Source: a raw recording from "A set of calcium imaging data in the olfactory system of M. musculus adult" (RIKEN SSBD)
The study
In vivo two-photon GCaMP imaging (Olympus FV1000) of the adult mouse olfactory system, from sensory neurons to mitral/tufted cells, comparing activity during nasal airflow and during odors at several dilutions.

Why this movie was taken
It is one trial of a concentration series with butyric acid, 'Hex' (hexanoic acid or hexanal) and blanks. A living, tracheotomized mouse receives artificial sniffing, one cycle per 0.6 s (inferred). GCaMP3 reports calcium in mitral/tufted cells of the olfactory bulb (dendrites in glomeruli, inferred). The odor, butyric acid 1:300, is inferred from the file label. Stimulus times are not recorded; onset at about 55 s is inferred from other trials. Both panels show the same 509 x 24 µm strip, 0.66 µm per pixel. Top: gray fluorescence, fixed contrast, gamma 0.8, lightly smoothed. Bottom: dF/F against the mean of 48-53 s, 4 µm blur: black no change, red +30%, yellow +80%, white +150% or more, blue -25%, cyan -50%. There are 207 frames, 0.106 s apart, each the mean of 3 scans, covering 48.0-69.8 s of a 73 s recording. Detector offset, motion and bleaching are uncorrected; the narrow strip shows only part of any structure.

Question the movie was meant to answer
Does calcium in mitral/tufted cells change during this odor trial, and if so where, when and in which direction?

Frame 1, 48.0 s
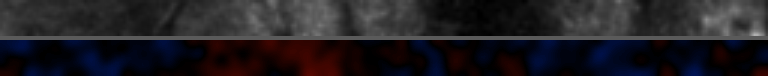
The olfactory bulb is relaying airflow-driven input before the odor arrives, and its mitral/tufted cells sit close to their resting calcium level. Each glomerulus collects axons from sensory neurons expressing one odorant receptor. These axons release glutamate onto the apical tufts of mitral/tufted cells, while periglomerular and granule interneurons restrain the output. Spikes and synaptic currents let calcium into the dendrites, where GCaMP3 brightens with a lag of tenths of a second. In this strip, several mottled patches tens of micrometers wide are probably slices through glomerular tufts. The dim gaps between them probably hold unlabelled cells, and the thin oblique dark line may be a small vessel.

Butyric acid will test which glomeruli are excited, which are suppressed and which ignore it. Artificial sniffing continues throughout, and in other work airflow without odor locks sensory neurons and mitral/tufted cells to the sniff, at least partly through mechanosensation (PMC7378796).

Now, one group of neighboring tufts near the middle, about 90 µm across, is slightly above its own baseline average, by roughly 5-10%, while tissue on both sides is slightly below. This could be one phase of sniff-locked or spontaneous activity, but one frame cannot separate that from noise or slight brain movement.

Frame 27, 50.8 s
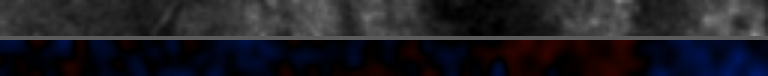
The mitral/tufted cells are still in their pre-odor state: calcium rises and falls a little with each artificial sniff, with no sustained change in any glomerular tuft. Nearly every territory brightens about once per 0.6 s, by only 3-12% around its own mean, so airflow alone is already pacing these cells. The two tufts beyond the wide dim gap swing most. In the middle group, the half nearer the oblique dark line peaks at about 10% near 49.4 and 50.0 s, while its other half stays within about 5%, so the two halves need not act as one unit and may belong to different glomeruli.

The glomeruli do not crest together. The far-end tufts lead, their neighbor follows about 0.1 s later, and the second half of the middle group comes last, about 0.17 s after the far end. Different timing of sensory input, or local inhibition, could set this order. The tissue stays in register to a fraction of a micrometer, so sideways movement is unlikely to make the rhythm. Any odor response must outlast or exceed these small sniff-locked swings.

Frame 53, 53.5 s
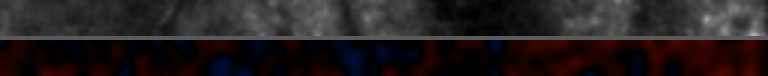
The mitral/tufted cells are still at rest, each territory following the sniff with its own timing and size. The two tufts beyond the wide dim gap crest about 10% above baseline at 51.2 and again at 51.7-51.8 s, dip to about 5-8% below between sniffs, and are weakly raised again now. Meanwhile, tissue about 65 µm wide beside the oblique line sinks to roughly 6-9% below its average from 52.6 to 53.3 s while its neighbors keep pulsing, and has recovered by 53.5 s.

Airflow probably drives the regular pulses. The slower dip could reflect local inhibition, a missed response to several sniffs, or an unusually active baseline in this territory, which was pulsing to about 10% earlier. Its breadth and the steady position of the tissue argue against sideways movement; a change in depth remains possible. With no change lasting beyond about a second, swings of about 10% are the level an odor response must exceed.

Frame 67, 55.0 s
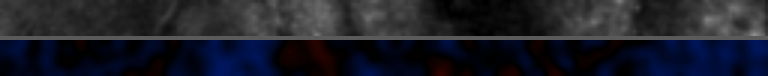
The mitral/tufted cells still show no clear odor response, but one glomerular territory is holding its calcium slightly low while its neighbors keep following the sniff. The tissue about 65 µm wide beside the oblique line, which dipped before 53.5 s, falls again by 53.8 s to roughly 6-8% below baseline and has since eased only to about 3-6%. Its far edge stays near the dark seam with the next tuft, which rose briefly by about 8-10% at 53.6 s, so the low signal probably belongs to one glomerulus.

Fewer spikes in these cells, through local inhibition or weaker airflow drive, could explain this. So could a baseline raised by their earlier sniff-locked activity, or slow depth drift. The dip starts before the inferred odor onset, so it cannot be credited to butyric acid.

Elsewhere, the tuft beyond the wide dim gap rises about 10% at 54.8 s and is back near baseline by 55.0 s, one more sniff-locked pulse. The fall to about -8% or -9% there and at the far end at 54.5 s is the trough of the same rhythm, with no sideways movement to account for it.

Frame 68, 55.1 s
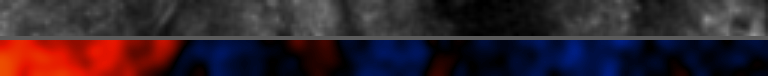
Mitral/tufted cells on the outer side of the oblique line have abruptly become active, the first change here that clearly exceeds the resting rhythm. Within one 0.1 s frame, calcium in this territory, at least 115 µm wide and cut off by the strip's end, goes from slightly below baseline to roughly 30-50% above it over most of its width. The rise stops along the oblique line, which now looks like a glomerular border, perhaps with a vessel in it.

Butyric acid is the likely cause: the timing fits the inferred onset, and in the blank trial these cells rise by no more than about 10%. Sensory axons carrying a responsive receptor would release glutamate onto these tufts together, and the resulting depolarization and spikes would let calcium in. One glomerulus or two adjoining ones could be involved. The line itself holds still and other tufts do not brighten, which argues against movement.

The territory across the line stays about 5% low without deepening, so new lateral inhibition is not evident there.

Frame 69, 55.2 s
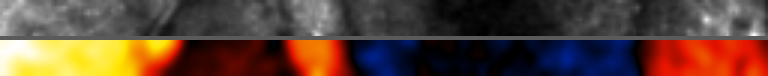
Butyric acid is now probably recruiting several glomeruli, each to its own degree. Calcium in the mitral/tufted tufts outside the oblique line has climbed from roughly 30-50% to about 80-130% above baseline in one 0.1 s frame, so sensory input and firing there are probably still building. The part beside the line is weaker and partly set off by a notch, perhaps a second glomerulus.

Two separate tufts have joined: the one beyond the dark seam, about 40 µm wide (roughly 40-60%), and the one at the far end of the strip (roughly 30-45%). Their later or smaller rise could reflect lower receptor affinity, stronger inhibition or GCaMP3's lag. Tufts between them stay near or slightly below baseline, a selective pattern that neither movement nor a global brain-state change easily explains.

The low territory across the line is now about 10% above baseline, through weak excitation or scattered light. Its quick recovery weakens the depth-drift explanation. A single sniff-locked burst is not yet excluded.

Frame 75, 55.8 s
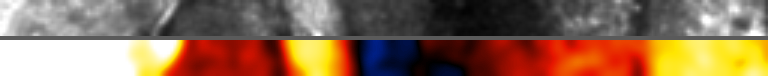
Butyric acid's apparent response is now holding in the most strongly driven mitral/tufted cells and spreading to a late-recruited tuft. Outside the oblique line, calcium has passed the display limit of +150% and stayed there for about 0.4 s, so any further rise is hidden. The activity has now lasted about a full 0.6 s sniff, making a single brief burst less likely.

The remaining glomeruli follow different time courses. The tuft beyond the dark seam peaked near +130-150% at 55.6 s and has eased to about +90-100%. The far-end tuft rose to 50-60%, dipped, then stepped to 80-90% at 55.7 s. Its inner neighbor stayed 5-10% low until 55.6 s, then jumped to 30-40% by 55.8 s. These late rises come about one sniff after the first onset, so a second inhalation probably delivered more odor, though slower receptor input or release from inhibition could also contribute.

The tuft just past the seam-side responder has dropped to about 7% below baseline since 55.1 s and stayed there, missing its usual airflow-driven pulse. In the blank trial it keeps pulsing and rises slightly, so this is probably a small odor-driven suppression. In other work such suppression in mitral/tufted cells usually accompanies reduced glutamate input (PMC8059884).

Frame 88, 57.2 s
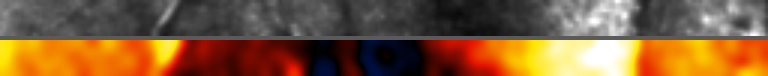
Butyric acid's apparent response is moving between glomeruli rather than rising and falling everywhere at once. Outside the oblique line, mitral/tufted calcium holds near or above +150% until about 56.3 s, then sinks to roughly 60%. The seam-side tuft falls from about +90-100% to 50% within 0.2 s and reaches baseline by 57.0 s, so its firing has probably almost stopped, leaving GCaMP3 to decay.

The tuft beyond the wide dim gap does the opposite: it climbs to about 65-70%, eases, reaches 110-130% at 56.5 s and is near 140%, locally above 150%, by 57.2 s. These steps are roughly 0.5-0.6 s apart, consistent with input building sniff by sniff. Because this tuft still strengthens, loss of odor alone is an unlikely reason for the early decline; receptor adaptation or inhibition by periglomerular and granule cells fits better.

The territory across the line also responds, peaking near 60-65% at 56.2 s and then pulsing more weakly, to about 30%, so the earlier weak rise was probably not just scattered light. The tuft past the seam-side responder eases from about 7% low to near baseline, but its airflow-driven pulses do not come back, so its cells are probably still held in check.

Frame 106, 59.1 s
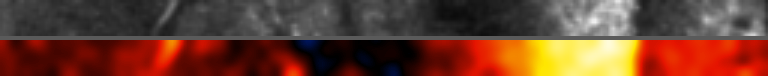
Butyric acid's apparent response is now strongest in two neighboring glomeruli, both paced by the sniff but not in step. Mitral/tufted tufts beyond the wide dim gap swing between about 75-80% and 130-140% above baseline, and the far-end tufts between about 30% and 70%. Each cycle takes roughly 0.6 s, matching the artificial sniff. The far-end tufts crest about 0.15 s before their neighbor, a quarter of a cycle, so one is falling while the other peaks. They already led it by about 0.1 s with airflow alone, which points to a lasting difference in receptor input timing or local inhibition, perhaps widened by odor. Their shared border stays put, so movement is unlikely. After an early decline, peaks in both glomeruli now hold steady.

Outside the oblique line, calcium sinks over two seconds from about 60% to 10-15%, suggesting that firing has largely stopped and GCaMP3 is decaying. A thin strand along that line stays brighter, at about 35-50%, and pulses with the sniff, so part of it is probably a labelled process, not only a vessel as suggested earlier. The territory across the line also keeps pulsing weakly, to 10-25%.

The tuft that was 7% low drifts to baseline, still without its usual sniff-locked pulses.

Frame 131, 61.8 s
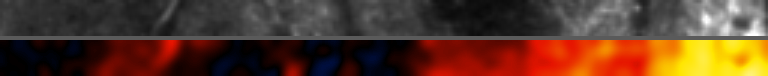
Mitral/tufted cells beyond the wide dim gap fire with every sniff until about 61.3 s and then stop, just as the far-end glomerulus strengthens. Calcium beyond the gap swings between about 75% and 135% on each 0.6 s cycle, reaches only about 110% at 61.3 s, and then falls without a break to about 40% by 61.8 s. The far-end tufts pulse between about 30% and 70%, still about a quarter-cycle ahead, and now reach 80-90%, their highest since about 56.5 s.

Odor delivery has probably just ended. In other trials of this series, including other odors and dilutions, still-active tufts fall at 61.3-61.7 s, and in the blank a weak decrease in this same tuft lifts at about 61 s. Loss of odor would stop the sensory axons driving this tuft, and the smooth fall, halving in about a quarter of a second, fits GCaMP3 decay. The neighbor's gain at the same moment suggests release from inhibition or a receptor that responds better as the odor thins; neither is shown here.

Signal in the wide gap falls with that tuft, so part of it is probably scattered light. Outside the oblique line, calcium is back near baseline, while the strand fades to roughly 20-30%.

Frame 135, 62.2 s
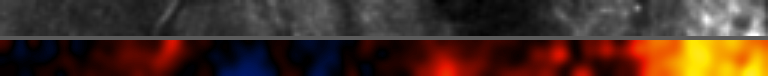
Mitral/tufted cells beyond the wide dim gap have probably nearly stopped firing, while the far-end glomerulus carries on. Calcium in the former falls steadily from about 40% to 10% above baseline in 0.4 s, still halving in about a quarter of a second, as expected if GCaMP3 is simply decaying. The 0.6 s rhythm predicted a new peak near 61.9 s, and none came, so this is a true lapse rather than a sniff trough. A few spots near 30% persist, perhaps single dendrites or cells that are still active or clearing calcium more slowly.

The far-end tufts crest at about 85-100% at 61.9 s, ease to 45-70% and begin to climb again, so they still answer each sniff. Their sharp border suggests separate receptor input. With odor delivery probably over, they may be driven by lingering odor, by release from inhibition, or by airflow acting on cells that remain excitable.

The dim gap loses signal alongside that neighbor, as scattered light should, but a spot near its inner edge stays at about 20-40%, so a labelled process probably lies there. Across the oblique line, tissue that responded earlier is within about 5% of baseline, no deeper than before odor.

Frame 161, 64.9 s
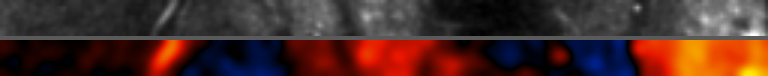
Several glomeruli are changing in the seconds after butyric acid probably stopped, each in its own way. Far-end mitral/tufted cells respond most strongly now: their sniff peaks reach about 100-110% at 62.4-62.9 s, then shrink steadily to about 75% at 64.7 s, with troughs of 50-60% falling to about 40%. Lingering odor that slowly clears, or fading release from inhibition, could explain this.

The tuft just past the seam-side responder had lost its airflow rhythm during the odor. It starts pulsing again at 62.5 s, less than a second after the probable offset, on a raised level, with peaks of about 15% growing to 25-30% at 64.9 s. The blank trial shows no such rise, so this is probably a rebound from odor-driven suppression.

The silent neighbor beyond the gap settles about 5-12% below baseline, and its sniff pulses are several times smaller than before odor, consistent with inhibition or reduced input. The seam-side tuft also sinks, to 6-9% low at 62.8-64.1 s, before a first weak pulse of about 12-14% at 64.8-64.9 s. The strand brightens to about 40-50% and pulses with each sniff, which suggests renewed activity in a labelled process rather than focus drift.

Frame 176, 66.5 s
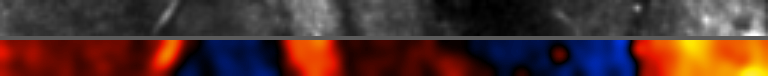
The mitral/tufted cells of two early responders, silent for several seconds, are firing again, one burst per sniff. After the weak pulse at 64.9 s, the seam-side tuft is near baseline at 65.1 s, reaches about 35% at 65.5 s, drops to about 12% by 65.8 s, reaches 45-50% at 66.0-66.1 s, falls to about 20% at 66.4 s and is rising again now. Cells outside the oblique line rise and fall weakly with it, to 8-15%, while the territory between stays about 5% low. This separation argues against movement and suggests shared drive to selected glomeruli.

Recovery from adaptation or inhibition, or a response to odor removal, could explain the return. It begins about three seconds after the probable end of odor delivery, and other odor trials of this series show a delayed return in the seam-side tuft while the blank does not. Airflow therefore paces the bursts but does not by itself explain them.

The far-end glomerulus pulses between about 35% and 60%, each peak tending lower than before, so it is still winding down. The tuft past the seam-side responder keeps pulsing, between about 5% and 20%. Beyond the wide gap, the silent neighbor remains about 5-12% low.

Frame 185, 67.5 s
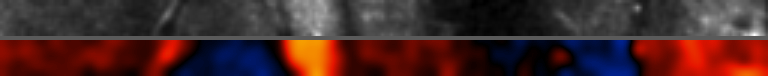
Mitral/tufted cells in the seam-side tuft are now active on successive sniffs, which confirms that airflow paces their return. Calcium climbs from about 40% to 60-65% at 66.7 s, eases to 40-45% at 66.9-67.0 s, reaches about 70% at 67.3 s, then slips to 50%. With the peaks at 65.5 and 66.0 s, that makes four spaced 0.5-0.7 s apart, each later one higher. Successive bursts arrive before GCaMP3 has fully decayed, so calcium probably accumulates.

Cells outside the oblique line rise to about 18-25% at 66.6 and 67.3 s, roughly in step. The far-end glomerulus keeps another phase, cresting about 0.2 s earlier: it is high at 66.5 and 67.0-67.2 s and low (20-30%) at 66.8 and 67.4 s. It also led the seam-side tuft before odor, so different sensory input timing or local inhibition could set this offset. The blank trial shows no such growing bursts, so airflow alone is a poor explanation; the earlier odor, or some lingering odor, has probably made these cells responsive to each sniff.

The tuft past the seam-side responder pulses to about 20-25% at 66.7 s, part of its own continuing rhythm. The two low territories remain about 5-10% below baseline, without deepening.

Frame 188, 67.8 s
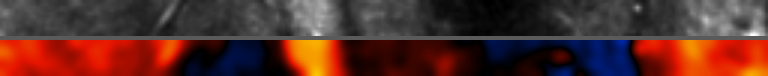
Mitral/tufted cells outside the oblique line are now being driven more strongly than at any earlier point in their late return. Their calcium falls to about 5-10% above baseline at 67.6 s, then climbs to about 30%, locally 40%, by 67.8 s across the whole visible territory, so many tufts are probably excited together by one sniff. The seam-side tuft eases to about 35-45%, then reaches 55-60% at 67.8 s, about 0.5 s after its last peak and still rising, as sniff pacing predicted.

The two rise almost together, the outer cells ahead by only about 0.05 s, less than one frame. A lead of this size was already present with airflow before odor, which hints at a small fixed difference in sensory input timing. The far-end glomerulus again keeps its own phase, peaking near 50% at 67.7 s and already easing as the others rise.

The territory across the line moves from about 6% low partway toward baseline, perhaps through scattered light, and the silent neighbor stays about 5-10% low. The drive is probably sniffed air or lingering odor acting on cells changed by the earlier odor, because the blank trial shows no such return.

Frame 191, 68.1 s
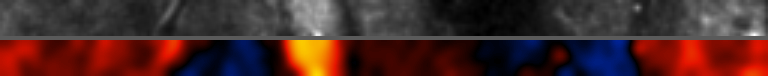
Mitral/tufted cells in the seam-side tuft have just completed a fifth burst since 65.5 s, again about one sniff after the last. Calcium climbs from about 55-60% to 70-80% at 67.9-68.0 s, then eases to about 60%. This is the highest peak of the return, slightly above the one at 67.3 s though still far below the roughly 130-150% of the first response, so bursts are probably still summing before GCaMP3 decays.

Cells outside the oblique line crest at 67.8-67.9 s near 30%, locally 40%, and drop to about 16% by 68.1 s. They peak and fall slightly ahead of the seam-side tuft, supporting earlier sensory input or a briefer burst there. Their calcium had almost cleared before this burst, so little of it was left over from the previous sniff.

The far-end glomerulus slides to about 15-20% and is just turning upward, leading the next cycle as its offset phase would predict. The territory across the line and the silent neighbor stay about 4-8% low; both rise by only a few percent with each sniff, so their share in this rhythm is small.

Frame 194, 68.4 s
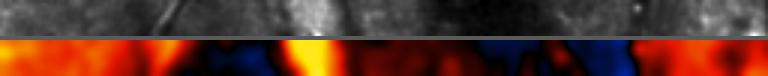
Mitral/tufted cells outside the oblique line are bursting again, about one sniff after their last burst and to a higher peak. Their calcium bottoms out near 14% at 68.2 s, then climbs to about 27% at 68.3 s and 40-50% by 68.4 s, with about 60% at the strip's edge. The preceding trough was twice as high as the one before it, while the rise itself grew only slightly, so leftover calcium accounts for much of the larger peak and stronger firing for the rest.

The seam-side tuft eases to about 40-45% at 68.2 s and returns to 70-80%, its sixth peak or still rising to it. It again trails the outer cells by less than a frame, and the far-end glomerulus leads both: it peaks near 35-45% at 68.2-68.3 s and is already easing. This repeated order, already present in the airflow rhythm before odor, supports glomerulus-specific input timing, although local inhibition could also set it.

The territory across the line again moves slightly toward baseline with its neighbors, probably partly scattered light. The silent neighbor rises from about 10% to 3% below baseline with this sniff, so it may be receiving weak input.

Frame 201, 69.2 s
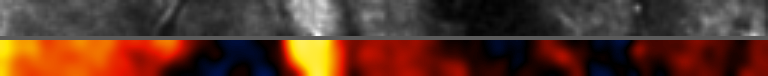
Mitral/tufted cells outside the oblique line and in the seam-side tuft are still strengthening with each sniff, while the far-end glomerulus loses calcium cycle by cycle. The outer cells fall to about 20% above baseline at 68.7 s, then climb to 45-55% by 69.1 s, with the strip's edge near 70%. Their trough rises again, from 14% at 68.2 s, so calcium keeps accumulating between bursts. The seam-side tuft dips to about 40%, then returns to 80-90%, its seventh peak.

The far-end cells again lead: they crest near 30% at 68.8 s and are falling as the others rise. Their peaks shrink from about 45% to 35% and now 30%, and their troughs from 15-20% to 12-14% and about 10%. These opposite trends argue against a general change in airflow or focus; fading input, adaptation or shifting inhibition could each contribute.

The silent neighbor swings from about 9% low to slightly above baseline with this sniff, as it began to do on the previous one, so its airflow-locked pulses are probably returning. The territory across the line stays slightly low.

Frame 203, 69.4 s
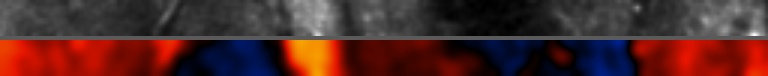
Mitral/tufted cells outside the oblique line and in the seam-side tuft are probably between bursts, while the far-end glomerulus is already answering the next sniff. The outer cells fall from about 45-55% above baseline to 25-30% in 0.2 s. The seam-side tuft lags slightly, staying near 65-75% at 69.3 s before dropping to 50-57%. That again fits earlier input, or a briefer burst, in the outer cells.

The far-end cells move the opposite way, barely changing at 69.3 s and then reaching roughly 20-28% at 69.4 s. Sensory drive therefore still reaches them despite their deepening troughs, and they lead the cycle as before. This opposition argues against movement or a shared brightness change.

The territory across the line sinks back to about 5% low as its active neighbors dim, supporting scattered light behind its partial recoveries. The silent neighbor also slips to about 5% low, the downstroke of a sniff-locked swing that resembles its pre-odor rhythm.

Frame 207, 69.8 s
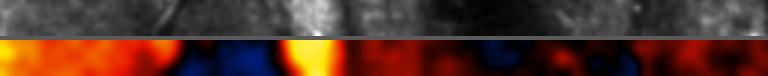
Mitral/tufted cells outside the oblique line and in the seam-side tuft fire another burst about one sniff after the last, and their late return is sustained to the end of the movie. The outer cells climb from 25-30% to about 50-65% above baseline by 69.7 s, near 80% at the strip's edge, then begin to ease. The seam-side tuft reaches about 80-90%, matching its previous peak, its eighth since 65.5 s. The far-end glomerulus again leads, cresting near 30% at 69.5 s, lower than before, and falling to about 10%.

The territory across the line stays about 5% low while its neighbors are brightest, so scattered light explains its earlier recoveries less well than I suggested. The silent neighbor again reaches baseline with this burst, so weak sniff-linked input is probably back.

Overall, calcium rose in selected glomeruli from about 55 s with distinct timings. One tuft was also slightly suppressed, losing its airflow rhythm until after the probable end of odor near 61.5 s. The late bursts follow that offset and are absent from the blank trial, so an off-response or renewed sensitivity to lingering odor fits better than airflow alone.

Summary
Each olfactory bulb glomerulus pools sensory axons carrying one receptor type, which excite mitral/tufted dendrites while local interneurons shape the output. From 48 to 55 s, airflow alone paced calcium in a 0.6 s rhythm of about 3-12%, with the far-end tufts leading and no large lasting change. At 55.1-55.2 s, cells outside the oblique line, the seam-side tuft and the far-end tufts rose within about two frames. The outer cells passed +150% by 55.8 s and faded to 10-15% by 59.1 s, and the seam-side tuft was at baseline by 57.0 s. The tuft beyond the wide gap joined about one sniff late, pulsed between 75% and 140%, and collapsed from 61.4 s, when odor delivery probably ended. The far-end glomerulus then gave its strongest peaks, about 100%, before declining steadily to 10-30%. From 64.8 s the seam-side tuft, and then the outer cells, returned in sniff-paced bursts, reaching 80-90% and 50-65% by 69.7 s. Odor input, adaptation and inhibition probably combine to produce these sequences.

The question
Mostly answered. Calcium clearly increases in mitral/tufted cells of selected glomeruli, starting at 55.1 s. The 55.2 s frame shows strong rises outside the oblique line, in the seam-side tuft and at the far end, while tissue between them stays near or slightly below baseline. The blank trial shows only weak changes at that time: up to about 10% outside the line, 35% in the seam-side tuft and 25% at the far end, so delivery itself contributes a little and butyric acid most. Small decreases also occur. The tuft past the seam-side responder sits about 7% low for a second from 55.1 s and loses its airflow rhythm until about 62.5 s, unlike in the blank; the tuft beyond the gap stays about 5-10% low for several seconds after its response. The 62.2 s frame shows the far-end glomerulus outlasting the others, and 67.8 and 69.8 s show the late return. Stimulus times are not recorded; offset near 61.5 s is inferred from shared timing across trials. Tissue outside this strip is unseen.

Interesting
1. Seam-side and outer cells go quiet, then return together from about 65 s with growing bursts, roughly three seconds after probable odor offset, while the far-end glomerulus declines. The blank has no such return, and other odor trials show one in the seam-side tuft. It could be an off-response, recovery from adaptation or renewed sensitivity to lingering odor. The return is clear; its cause is not. Record odor concentration and sniff timing, and vary odor duration.

2. Glomeruli keep different sniff phases: far-end cells lead the others by about 0.1-0.2 s, already with airflow alone, while outer cells lead the seam-side tuft by only about 0.05 s. Receptor-specific input timing or local inhibition could set this. I am confident of the far-end lead, less of the smaller one. Faster imaging of sensory axons and mitral/tufted cells, with airflow recorded, would test it.

3. The tuft beyond the gap is excited by butyric acid at 1:300 but sits slightly low in the 1:8100 and blank trials, so it may need a high concentration. When it collapses, its far-end neighbor strengthens. Mutual inhibition is a guess; image the sensory axons across dilutions, and block GABA receptors locally.

